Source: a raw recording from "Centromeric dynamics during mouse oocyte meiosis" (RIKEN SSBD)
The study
The collection holds confocal time-lapses of mouse oocytes in meiosis, on SUMO, PIAS ligases, Sgo2 and PP2A at centromeres, and on centromeric cohesion.

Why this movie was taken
It is one of several recordings of oocytes expressing mEGFP-PIAS1, a SUMO ligase fusion; a parallel set uses the dominant-negative C350S form. It was not chosen for what it shows and may be uneventful. Left panel: fluorescence, a maximum projection of 10 planes 2.7 µm apart, with mEGFP-PIAS1 in green and H2B-mCherry (chromosomes) in magenta. Right panel: transmitted light, middle plane only. Each field is 30 µm wide (0.094 µm per pixel), so only part of the oocyte may be in view. There are 105 frames, about 9.46 min apart, from 0 to 983.4 min; 13 are missing and black. The stage at the first frame is not recorded and no stimulus time is given. Whole-field jumps are probably microscope re-centring. Images are smoothed, gamma 0.8, with fixed contrast per channel, so a weak channel can show mostly background; bleaching is uncorrected. Projection hides depth.

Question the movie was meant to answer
Not stated in the record; probably, where is mEGFP-PIAS1 relative to the chromosomes, and does this change over time?

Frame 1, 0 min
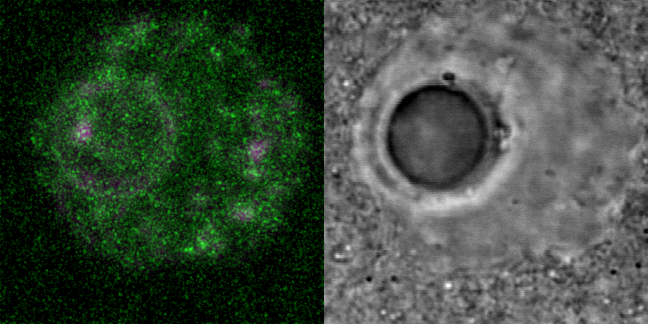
This is a mouse oocyte still arrested in prophase I, with its germinal vesicle (the large nucleus) intact. In transmitted light the smooth nucleoplasm, roughly 24 µm across, stands out from the granular cytoplasm and holds one dense, round nucleolus-like body about 9 µm wide. Chromosomes at this stage are decondensed, homologs already joined by crossovers and sister-chromatid cohesion. On resumption, rising CDK1 activity normally breaks down the envelope, the bivalents condense, a spindle forms and homologs separate at anaphase I, while Sgo2-PP2A protects centromeric cohesion until meiosis II. PIAS1 is a SUMO E3 ligase, so where it sits relative to chromatin suggests where it could promote SUMO attachment, although location alone does not show activity.

Here mEGFP-PIAS1 is weak but enriched in the nucleus over the cytoplasm, diffuse with brighter patches. H2B-mCherry forms a faint, incomplete rim around the nucleolus-like body, plus denser clumps on that rim and toward the nuclear periphery, probably chromocentres of clustered pericentromeric heterochromatin. Several PIAS1 patches coincide with or adjoin these clumps, suggesting chromatin association, though projection could superimpose separate structures. The partial rim hints at chromatin gathering around the nucleolus, as in oocytes nearing competence, but the signal is too noisy to classify it.

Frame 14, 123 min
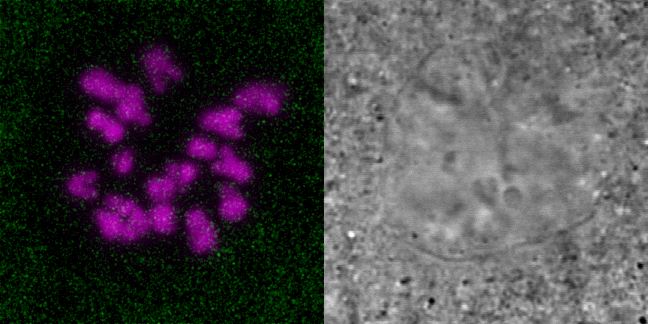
The oocyte has resumed meiosis: germinal vesicle breakdown falls between 66 and 85 min, and by now its chromosomes have condensed into separate bodies. The nucleolus-like body, still full-sized at 66 min, has shrunk to a small remnant by 85 min and is barely traceable now. CDK1 activation probably drives this, phosphorylating nuclear pore, lamina and nucleolar proteins. A wrinkled boundary still encloses a granule-poor zone, probably collapsed envelope membrane that slows organelle entry.

H2B-mCherry shows tangled, thread-like chromatin at 85 min, then compact bodies that spread apart by 123 min. About 17 can be separated, compatible with the expected 20 bivalents given overlap. They form no plate, so this is early prometaphase I. Condensation concentrates H2B, though the abrupt brightening probably also reflects more H2B-mCherry loading or an imaging change.

mEGFP-PIAS1 loses its nuclear enrichment in the same interval, too abruptly for gradual bleaching; dilution into the much larger cytoplasm is likeliest. The few specks over the chromosomes barely exceed noise, so centromeric retention is unproven.

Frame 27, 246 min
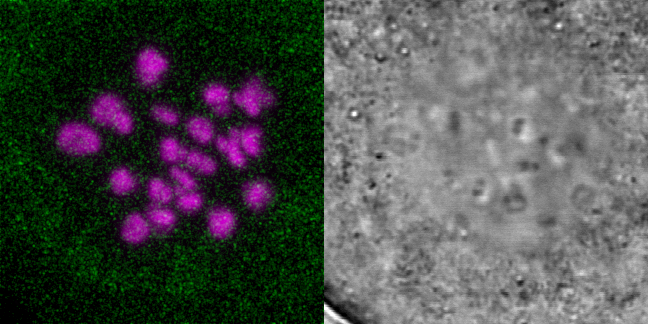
The oocyte is still in prometaphase I, and its bivalents are probably being gathered by a developing spindle. They first lie mostly around a chromosome-poor centre at 142–161 min, then refill it from 189 min and draw closer by 246 min. In other mouse oocytes, chromosomes collect on the surface of an early spherical spindle as a prometaphase belt before biorienting (PMC12457643); this could be that belt seen obliquely, although projection hides the spindle axis. About 20 bodies can now be separated, supporting intact bivalents, and many look rounder and more compact. One shows a clear hollow centre at 189 min and another a fainter one, probably ring bivalents closed by crossovers on both arms.

The wrinkled boundary disperses between 123 and 189 min, but a granule-poor zone persists, as expected if spindle microtubules exclude organelles. The oocyte edge enters view from 208 min, through re-centring or spindle migration.

mEGFP-PIAS1 gives a cytoplasmic haze that brightens steadily from its low point after nuclear breakdown, probably as more fusion protein is made. Signal over chromatin rises with it, slightly above the surrounding cytoplasm, without centromere-like foci. H2B-mCherry hardly changes meanwhile, and sibling oocytes expressing the C350S form show no such excess over similarly bright chromosomes, so weak chromatin binding explains it better than mCherry bleed-through.

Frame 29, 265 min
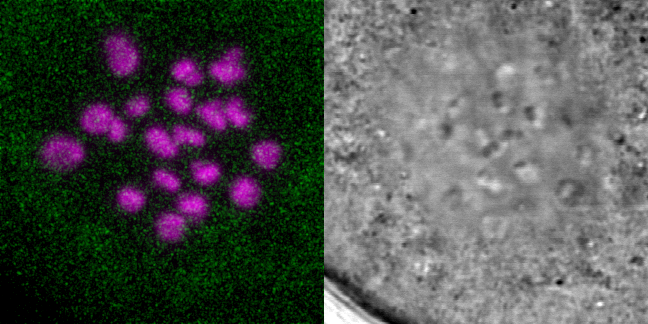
The bivalents are turning as a group, while remaining in prometaphase I without a plate. Between 246 and 265 min the outer ones all circulate the same way around the group's centre, by about 20°, most of it before 255 min, and they largely keep their neighbours. Independent chromosome movements would not do this, so they are probably carried together by a turning spindle or by the whole oocyte rolling; without labelled microtubules the two cannot be separated.

Within this shared turn, individual bivalents still shift: those near the centre regroup, opening a gap below them, as expected while kinetochore attachments are being made and corrected. The group spreads slightly, so the drawing together seen up to 246 min has not continued. The cell edge enters further, but the chromosomes approach it by only about 1 µm, too little on its own to show spindle migration.

mEGFP-PIAS1 keeps accumulating slowly as a cytoplasmic haze, with specks over chromatin and no resolved centromeric foci.

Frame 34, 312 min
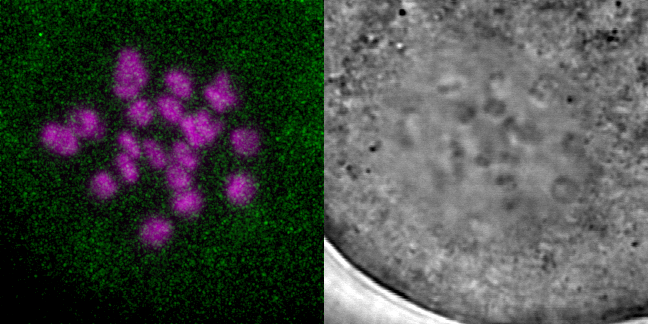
The oocyte is still in prometaphase I, and its bivalents are now moving individually rather than turning as a group. Outer bivalents no longer circulate the same way round, so the earlier shared turn has largely stopped. The inner bivalents regroup most: a crowded central cluster opens by 284–293 min, when 20 bodies can be separated, as expected for a full set of intact bivalents. By 312 min several inner ones converge into a loose file, although projection may stack them. They are probably still being pulled by changing kinetochore–microtubule attachments. No plate forms, about four hours after envelope breakdown.

The group's centre is about 3.5 µm nearer the visible cortex than at 265 min, continuing the smaller approach seen before. This could be early spindle migration; oocyte rolling or a focus change would do the same.

mEGFP-PIAS1 remains a brightening cytoplasmic haze without repeatable centromeric foci. Specks over chromatin stand out more at 312 min partly because H2B-mCherry is dimmer, so this does not show recruitment.

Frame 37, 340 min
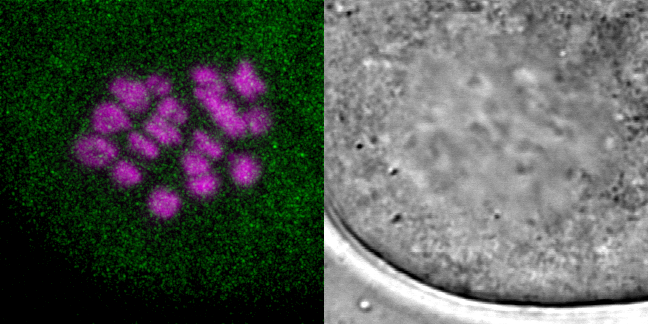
The bivalents are drawing together, and many are now stretched in the same direction, which suggests that the spindle is pulling more of them along a common axis. From 312 to 340 min the group shortens from about 20 × 19 µm to 18 × 15 µm, contracting at both steps. By 340 min several inner bivalents are elongated and lie roughly parallel, as expected if homologous kinetochores are being pulled toward opposite poles while crossovers and cohesion hold them together. Rounder neighbours may be viewed end-on or not yet stretched. The oocyte remains in prometaphase I: the bivalents still fill a broad area with gaps, although a tilted spindle could spread out a developing plate.

The approach to the visible cortex slows: the group's centre comes less than 1 µm closer in this interval, after about 3.5 µm in the one before.

mEGFP-PIAS1 haze keeps brightening, with scattered specks over chromatin but no consistent centromere-like foci.

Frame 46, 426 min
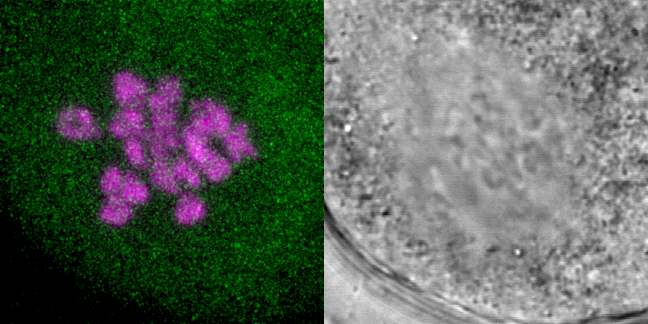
The oocyte is still in prometaphase I, about six hours after envelope breakdown, and its spindle is probably now elongated, although its bivalents are not yet aligned on a plate. At 359 min at least five bivalents lie stretched and parallel, and much of this orientation lasts to 397 min, supporting opposed pulling on homologous kinetochores. The granule-poor zone also becomes more oval, its long axis roughly matching that stretch, as expected if a bipolar spindle is excluding organelles.

Order does not then build steadily. By 416–426 min the central bivalents crowd and overlap, and fewer share one direction, probably through a tilting spindle or reorienting bivalents. The group's overall span hardly changes, partly because one bivalent stays apart at its edge; its hollow centre suggests a ring bivalent seen face-on. Homologs have not visibly separated. The group creeps about 1 µm nearer the visible cortex, extending the slow approach under way since the edge came into view, which could be spindle migration or gradual oocyte rolling.

mEGFP-PIAS1 haze continues to brighten. Signal over chromatin stays about a quarter above it, but specks do not persist as paired centromeric foci.

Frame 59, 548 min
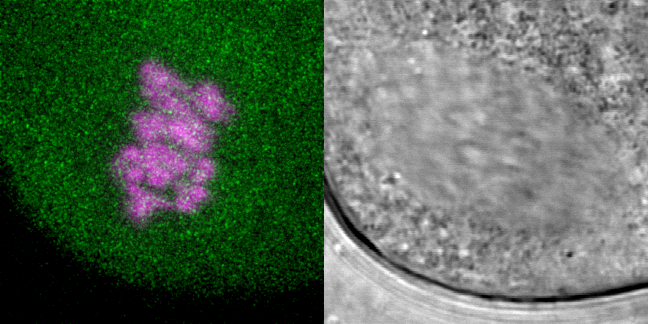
The oocyte's bivalents have gathered onto what is probably a metaphase I plate seen nearly edge-on, about eight hours after envelope breakdown. They are still scattered at 444 min, but by 492 min the outlying bivalents have moved closer and many lie stretched in parallel within a compact disc, as expected when homologous kinetochores are under opposed pull.

The disc then becomes a band about 15 µm long and 8–10 µm wide between 530 and 548 min. Its length matches the earlier disc's diameter, so this abrupt change is probably mostly the spindle or oocyte tilting, with some further congression. The granule-poor zone lengthens across the band and contains faint streaks along its axis, supporting a bipolar spindle seen from the side. Homologs have not visibly separated. The group lies nearest the visible cortex at about 473–501 min, then returns to roughly its 426 min distance, so the slow approach has stopped.

mEGFP-PIAS1 haze brightens gradually through the whole interval, as it has since shortly after nuclear breakdown, so continued expression is likelier than a late change in optical access. Signal over chromatin rises about in proportion, staying roughly a quarter above the cytoplasm without paired centromeric foci; this shows continued weak binding rather than new recruitment.

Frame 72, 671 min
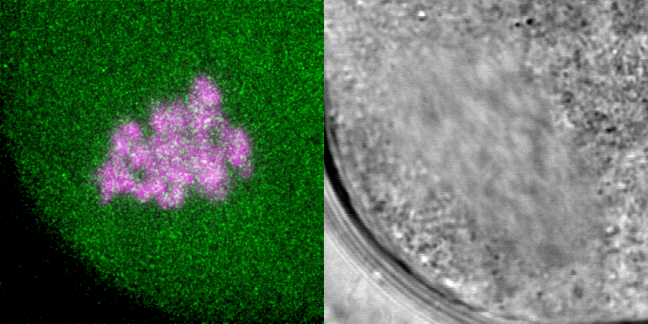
The oocyte is still in meiosis I, about ten hours after envelope breakdown, and its bivalents hold a band-like plate for most of an hour before it broadens again. The band lasts from 548 to 596 min and is narrowest at 596 min, when the granule-poor zone is about 31 µm long and streaked across it, as expected for a spindle seen from the side. Even then alignment is incomplete: at 577 min one stretched bivalent stands off the band toward one pole, then rejoins it.

By 615 min the band has opened into a group roughly 15–16 µm in both directions, though many bivalents still lie stretched in parallel. A hollow, unstretched ring bivalent sits about 5 µm off toward one pole at 615–634 min, so it is probably not yet bioriented. The granule-poor zone shortens at the same time, so tilt also broadens the projection. By 671 min the outliers have rejoined a more compact group. Across the interval the group and the zone's long axis have both turned the same way, supporting rotation of the whole spindle or oocyte. Homologs have not separated, and the distance to the visible cortex is little changed. Unaligned bivalents could be delaying anaphase through the spindle checkpoint, but timing alone does not show this.

mEGFP-PIAS1 becomes more enriched on the chromosomes: signal over chromatin climbs from about a quarter above the cytoplasm to nearly half above it by 671 min. H2B-mCherry brightens far less, and C350S-expressing siblings show no such excess, so bleed-through cannot account for it. The haze itself rises only modestly, and paired centromeric foci are not resolved.

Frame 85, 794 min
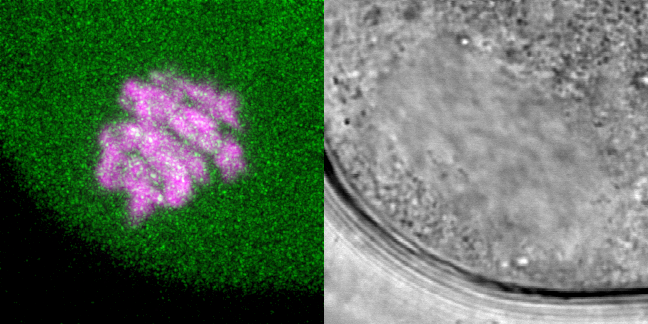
The oocyte remains in meiosis I about 12 hours after envelope breakdown, with its bivalents under sustained bipolar tension but not held in a narrow plate. They tighten into a wedge-shaped band by 709 min, when streaks in the granule-poor zone run across it, as expected for spindle fibres in side view. Many then stretch along that axis. A hollow ring bivalent at the group's margin at 756 min suggests incomplete biorientation, and the group spreads again to about 13 µm along the axis by 794 min; tilt could contribute.

The dark gaps at 794 min run parallel to the spindle axis, so they separate neighbouring bivalents; homologs moving apart would open a gap across it. Many mouse oocytes have entered anaphase by now, so a checkpoint delay is possible, but PIAS1 expression, imaging stress or culture could also contribute. The group ends about 2 µm nearer the visible cortex, mostly after 766 min, which renewed spindle migration or oocyte rolling could explain.

mEGFP-PIAS1 enrichment on the chromosomes grows to about one and a half times the cytoplasmic level by 709 min and then levels off, although H2B-mCherry goes on brightening. That mismatch again argues against bleed-through. The signal covers the bivalents broadly, with uneven specks but no consistent paired centromeric foci.

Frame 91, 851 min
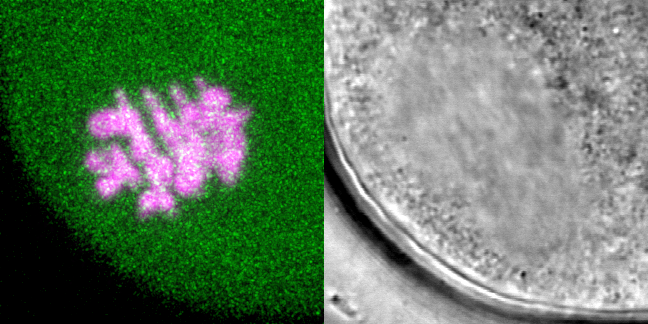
The oocyte is still in meiosis I about 13 hours after envelope breakdown, and its bivalents are under clear tension along one axis, although homologs have not separated. The stretched bivalents stay largely parallel and keep a similar direction to 842 min, then turn together by roughly 20–25° by 851 min. The granule-poor zone turns the same way, so the whole spindle or oocyte has probably rotated, carrying its attached chromosomes.

By 851 min several bivalents taper into thin tips toward one pole. Mouse centromeres lie near chromosome ends, so these are probably centromeric regions drawn out by kinetochore microtubules while cohesion and crossovers resist. Rounder bodies persist at the group's margin and the ends are staggered, so a narrow plate is still absent, although tilt may exaggerate this. The chromosomes come no nearer the visible cortex in this interval.

mEGFP-PIAS1 stays about one and a half times as bright over the chromosomes as in the cytoplasm, with no further rise. It is spread along the bivalents and forms no foci at the tapered tips, so it is chromosome-associated but not visibly concentrated at centromeres.

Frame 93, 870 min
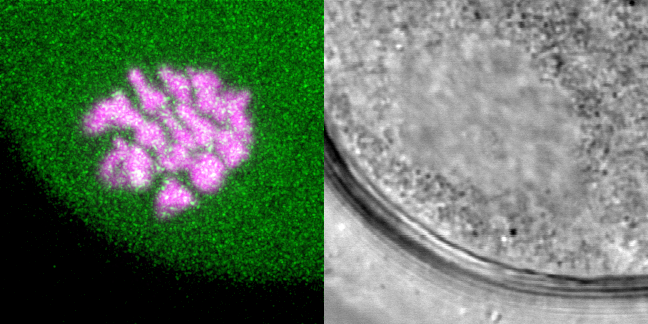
The oocyte remains in meiosis I, and its bivalents are still stretched along a shared axis while some reorient individually. Through 860 min the group largely keeps its arrangement. By 870 min the parallel bivalents have swung back by about 10°, opposite to the turn seen at 851 min, and clearer gaps separate them. The granule-poor zone swings back with them, so the spindle or oocyte is rocking rather than rotating steadily. The gaps run along the stretch, between neighbouring bivalents, so homologs have not separated.

At the group's margin, several lobes become a rounded body with a dimmer centre by 870 min, possibly a ring bivalent turning face-on, though overlap could look similar. Another bivalent stands more clearly apart. The thin tips seen at 851 min are mostly blunter, and the granule-poor zone shortens from about 26 to 22 µm, probably because the spindle is tilting, although reduced tension is possible.

The chromosomes lie about 1 µm nearer the visible cortex, but a thicker granular layer now separates the granule-poor zone from it. Oocyte rolling or a focus change therefore fits better than spindle migration.

mEGFP-PIAS1 remains enriched over the chromosomes, nearly one and a half times the cytoplasm. It is uneven, with a bright patch on the rounded marginal body at 870 min, but shows no consistent paired centromeric foci.

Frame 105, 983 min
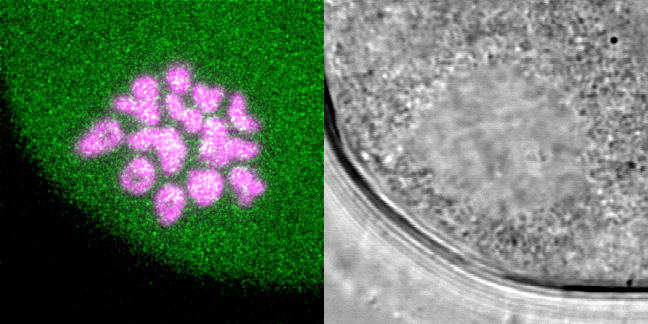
The oocyte ends the recording still in meiosis I, about 15 hours after envelope breakdown, with its bivalents losing their shared alignment. They stay mostly stretched and parallel through 927 min, then loosen from 946 min into shorter, rounder, better-separated bodies. About 17 or 18 can be distinguished, fitting 20 intact bivalents with overlap, and neither separated homologs nor a polar body appears.

Spindle tilt toward an end-on view could explain much of this: the granule-poor zone shortens from about 22 to 16 µm and becomes round, while the chromosome group widens to a disc about as broad as its earlier plate was long. The hollow centres, one clear at 946 min and several by 983 min, fit tilt less easily, since a bioriented ring seen from the pole should look edge-on. Some outer bivalents may therefore have lost tension or never fully bioriented, which could sustain a checkpoint arrest, though prolonged imaging or PIAS1 expression might contribute. The rounded body at 870 min was two overlapping bivalents, one a ring, because they separate by 889 min.

mEGFP-PIAS1 stays about 40% brighter over the chromosomes than in the cytoplasm. It marks whole bivalents unevenly, and its brighter patches partly recur from one frame to the next, so they are not pure noise, but even well-separated bivalents show no paired centromeric foci.

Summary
Meiosis I begins when CDK1 activity dismantles the germinal vesicle. Condensed homologs, held together by crossovers and cohesion, are then pulled toward opposite spindle poles until the checkpoint permits anaphase. This oocyte began in prophase I arrest, and its nucleus broke down between 66 and 85 min. Separate bivalents appeared by 123 min, and about 20 could be counted by 246 min. They turned as a group at 246–265 min, then moved individually and began stretching in parallel at 340–359 min. Together with the elongating granule-poor zone, this suggests a bipolar spindle. From about 227 to 470 min the chromosomes came roughly 8 µm nearer the visible cortex, then stayed near that distance until a further approach of about 2 µm by 794 min. A band at 548–596 min was probably an incompletely aligned plate seen edge-on; it had reopened by 615 min, partly through tilt. Bivalents remained under tension along a shared axis, clearest at 794–860 min, while the spindle or whole oocyte turned back and forth. From 946 min they rounded and lost common orientation, as the spindle region shortened and probably tilted end-on. No homolog separation or polar body appeared by 983 min, about 15 hours after nuclear breakdown.

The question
The movie answers this in large part. At 0 min, mEGFP-PIAS1 is enriched in the nucleus, with patches on or beside chromatin clumps, although projection could superimpose them. This enrichment disappears between 66 and 85 min, with nuclear breakdown; dilution into the cytoplasm is the likeliest cause. The protein then accumulates steadily as a cytoplasmic haze. Over the chromosomes it is only about a quarter brighter than in the cytoplasm until roughly 540 min, then climbs to about one and a half times by 709 min and stays near that level to the end. Bleed-through from H2B-mCherry does not explain this: the excess grows many times faster than H2B-mCherry, and sibling oocytes expressing the C350S form show none over similarly bright chromosomes. PIAS1 therefore leaves the nucleus, then gathers on the bivalents during prolonged meiosis I. It is spread unevenly along them, without consistent paired centromeric foci, so centromeric concentration is not shown here. SUMO ligase activity was not measured.

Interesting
1. The oocyte did not enter anaphase I despite hours of bivalent stretching. A checkpoint arrest is plausible, but low confidence. Two sibling PIAS1-expressing oocytes separated their homologs in the same recording period, roughly 7 to 9.5 hours after nuclear breakdown, while another showed no division in the frames examined, so neither PIAS1 expression nor imaging blocks division outright. Compare uninjected and C350S-expressing oocytes, image Mad2 and securin, and add an Mps1 inhibitor.

2. PIAS1 gathers on chromosomes late in meiosis I, and the C350S form does not. Recruitment may need an intact ligase domain or a SUMO-modified partner, with moderate confidence, because only two C350S oocytes were compared and rising expression could also load binding sites. Match expression levels, co-label kinetochores, and test recruitment with a SUMO E1 inhibitor.

3. Bivalents shortened and several showed hollow centres from 946 min. Some may have lost tension after a long delay, but confidence is low because an end-on view would also shorten and round them. Their continued pairing argues against wholesale cohesion loss. Label kinetochores and microtubules, measure inter-kinetochore distance in 3D, and test for cold-stable fibres.

4. The chromosomes approached the visible cortex early but stopped about 14–15 µm away, then came only a little closer. Spindle migration may have stalled, with low confidence because the oocyte may roll and its nearest cortex may lie outside the field. Image whole oocytes with labelled actin and spindle poles, using cytoplasmic landmarks to subtract rolling.

